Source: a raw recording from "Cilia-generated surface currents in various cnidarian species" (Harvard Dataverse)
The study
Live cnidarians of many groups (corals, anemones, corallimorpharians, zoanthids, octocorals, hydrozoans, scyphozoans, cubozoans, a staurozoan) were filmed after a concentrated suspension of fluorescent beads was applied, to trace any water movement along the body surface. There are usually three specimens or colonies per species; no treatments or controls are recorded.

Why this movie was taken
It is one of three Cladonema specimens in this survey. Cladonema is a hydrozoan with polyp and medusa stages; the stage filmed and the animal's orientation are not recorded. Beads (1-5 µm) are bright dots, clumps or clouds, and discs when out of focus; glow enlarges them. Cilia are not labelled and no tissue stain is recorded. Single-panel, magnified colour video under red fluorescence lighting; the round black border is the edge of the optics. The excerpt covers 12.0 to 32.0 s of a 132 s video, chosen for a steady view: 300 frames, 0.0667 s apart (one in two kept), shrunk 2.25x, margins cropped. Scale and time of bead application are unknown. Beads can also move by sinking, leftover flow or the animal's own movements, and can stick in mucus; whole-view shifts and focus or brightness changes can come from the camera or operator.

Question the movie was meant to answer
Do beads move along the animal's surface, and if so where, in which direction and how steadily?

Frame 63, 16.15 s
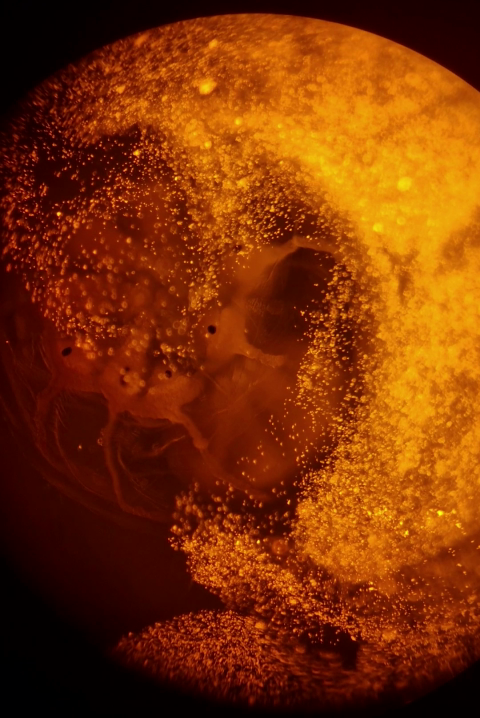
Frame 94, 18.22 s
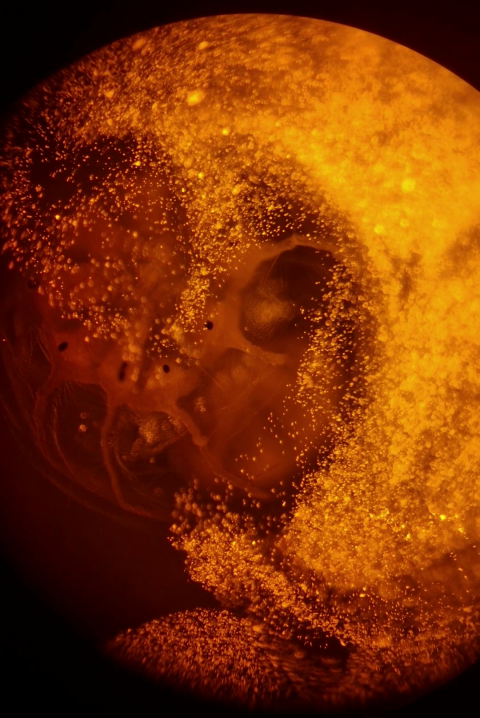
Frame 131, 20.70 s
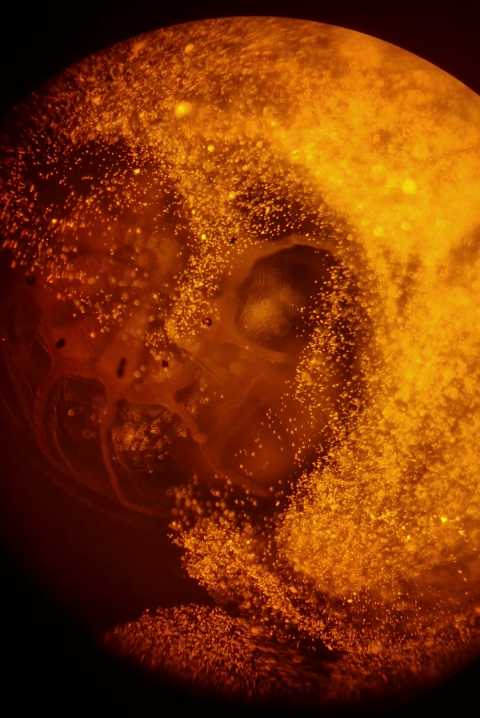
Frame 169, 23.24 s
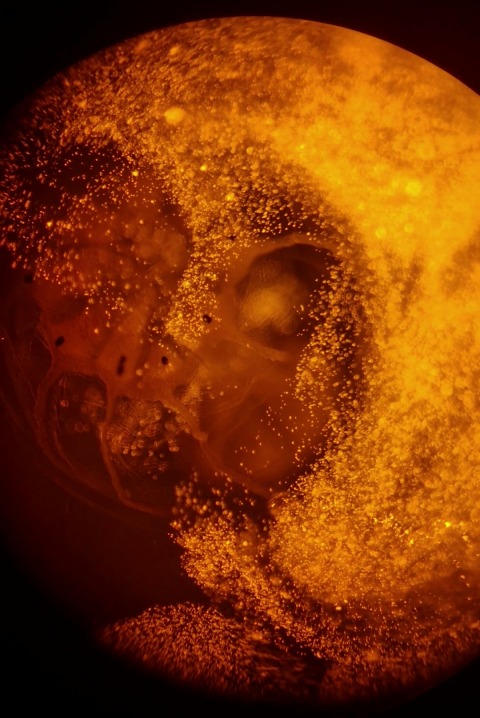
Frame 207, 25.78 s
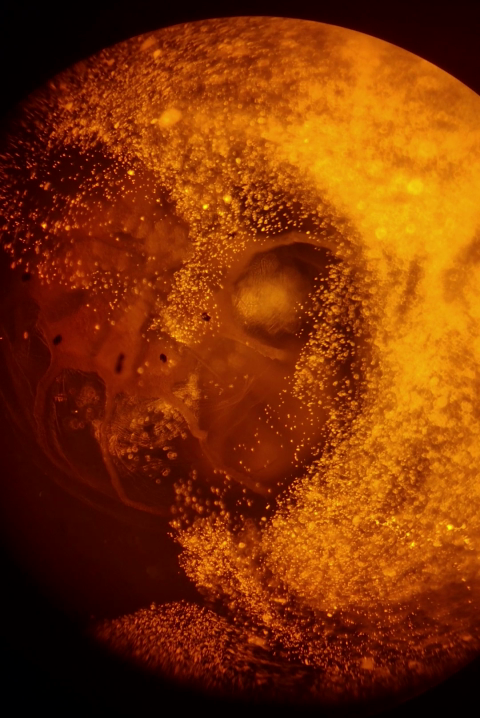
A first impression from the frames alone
Two opposing bead streams end at one fixed point on the margin. Seen: a tongue from the dense cloud and a weaker stream along the far flank run toward the same place. The tongue's tip then gains almost no ground for over 10 s although beads keep arriving, and one followed bead swells to a disc and fades there near 28.5 s. Inference: water leaves the plane of view at a localised inlet past the margin, probably into the bell cavity. Hydromedusae are known to refill after a contraction, but an inlet this localised and lasting is not predicted by the background. Sinking or leftover flow would not readily drive beads from opposite sides to one spot.

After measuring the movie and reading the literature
Beads drawn into jellyfish bell at one spot
In 3 of 3 filmed Cladonema jellyfish, tracer beads stream to one small spot at the bell opening and blurred beads then appear inside the bell; in 2 of 3 the flow there also reverses, which suggests slow refilling after a squeeze, although that cause was not tested.

What could not be shown comes first. The drive is untested: there is no depth, scale or ciliary block, so water volume cannot be balanced against bell expansion. A link between wall motion and bead entry in specimen 2 that first looked strong (0.84) fell to 0.40 on better tracking, no better than shifted data.

What is seen is firm. In specimen 1, velocity mapping finds one strong sink at about (168,324), with inward speed falling with distance, and no such sink at three control centres. Streaks from the top and from the left end there; the left stream fades by frames 155-245, so the two-sided part is shorter than the first reader stated. For about 16 s the tip of the bead tongue moves only a few pixels while traces keep arriving and vanish. The one bright bead followed swells to a disc and is gone by frames 250-252. The point is fixed in the view; the central ocellus moves about 27 px up the image meanwhile.

Blurred beads then appear in two formerly dark compartments of the bell, while controls hardly change. In a projection this is strong but not conclusive evidence of entry into the cavity. In specimen 2 a bead cloud fans out inside the bell outline from a narrow entrance. In specimen 3 a thin thread curls over the margin late in the clip and a blurred cluster builds inside, with an interior patch rising from 14.9 to 28.1 while an inside control stays flat. Entry at one spot is thus seen in 3 of 3 specimens.

The flow reverses in 2 of 3. In specimen 1 it runs radially outward in the first 9 frames, turns near frame 20, peaks near frame 60 and declines. In specimen 2 the cloud is pulled back in frames 55-90, then drawn in again. Outflow followed by declining inflow is what a squeeze and refill would give, and in specimen 1 the inlet side lengthens from 157 to 177 px over the same period. Yet other dimensions hardly change, and late inflow is large relative to expansion.

I favour refilling through the velar opening (about 65%), with a ciliary contribution or slow margin reshaping as live rivals.

The source paper reports no surface currents in hydrozoans, and the passages read do not mention this intake. The nearest opened work shows refilling on relaxation in Eutonina; trachymedusae refill in about 0.3 s. What remains new is the localised intake of at least 17 s in Cladonema. A side view with sparse beads and an outlined bell volume would decide the cause.

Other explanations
1. Cilia-driven intake inside the bell, alone or added to refilling (about 20%). For: inflow lasts at least 17 s and levels off; expansion seems small late; wall coupling is unproven in specimen 2. Against: reversal in 2 of 3 specimens; no compensating outflow seen; the source paper reports no ciliary surface current in any hydrozoan (it does mention internal gastrovascular flow). Untested: no ciliary block, no side view.
2. Slow active reshaping of margin or velum, or body tilt, moving water without whole-bell refilling (about 8%). For: only the inlet side lengthens clearly in specimen 1.
3. Beads sticking or piling up at the tip (under 3%). Against: kymograph traces end while the tip does not advance; compartments beyond it fill.
4. Sinking or leftover flow (under 3%). Against: two directions converge on one spot and reverse in time; neighbouring clouds are almost still.
5. Two streams passing at different depths (under 3%). Against: no trace continues past the spot.
6. Beads passing under or over the animal, or into the gut, instead of the bell cavity (about 7%). Against: in specimen 2 the cloud fans out inside the bell outline, short of the manubrium-like mass. Not excluded without depth.
7. Camera, focus or stage shift (under 2%). Whole-view motion is a few px/s, mainly in the first frames.

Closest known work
Nearest: PMC6784291 (opened by passages), Eutonina indicans hydromedusa, PIV: flow outward in contraction and into the subumbrellar cavity during relaxation, refilling it. Same: hydromedusa, outflow then inflow through the bell opening. Differs: free-swimming pulsation, reduced velum. Left as new: a localised intake lasting at least 17 s in Cladonema between contractions.
PMC8180259 (opened by passages): Trachymedusae refill in about 0.3 s, incomplete at 0.42 s in one species. Same: contraction and refill. Differs: tens of times faster, bell kinematics and not tracers.
PMC13111671 (opened by passages): the source; reports no hydrozoan surface currents; this intake is not in the passages read.
PMC3577916 (not opened, abstract): cubomedusa jetting wakes.
PMC11985073 (not opened, abstract): Cladonema feeding behaviour; no flow in its abstract.

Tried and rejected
Template tracking with integer per-frame updates missed slow drift and reported immobile tissue; replaced by subpixel chained tracking. The dark-spot tracker jumped for the 'top' and some neighbouring ocelli; only the central track is used. The specimen 2 wall correlation of 0.84 is withdrawn as support: re-tracking gave 0.40, within a circular-shift null. The specimen 2 corner-to-wall distance jumped between 110, 64 and 100 px, a tracking failure. The specimen 2 radial wedge measure outside the mouth was inconsistent and is reported as adverse. Specimen 3 apex-to-wall distance drifted from 201 to 170 px with blurred apex beads and is not used; its early patch PIV was mixed with whole-animal drift. A mean of three bell dimensions in specimen 1 was noisy and fell in frames 100-160. Absolute volume balance not possible. Literature searches for slow refilling or ventilation in Cladonema found nothing matching.

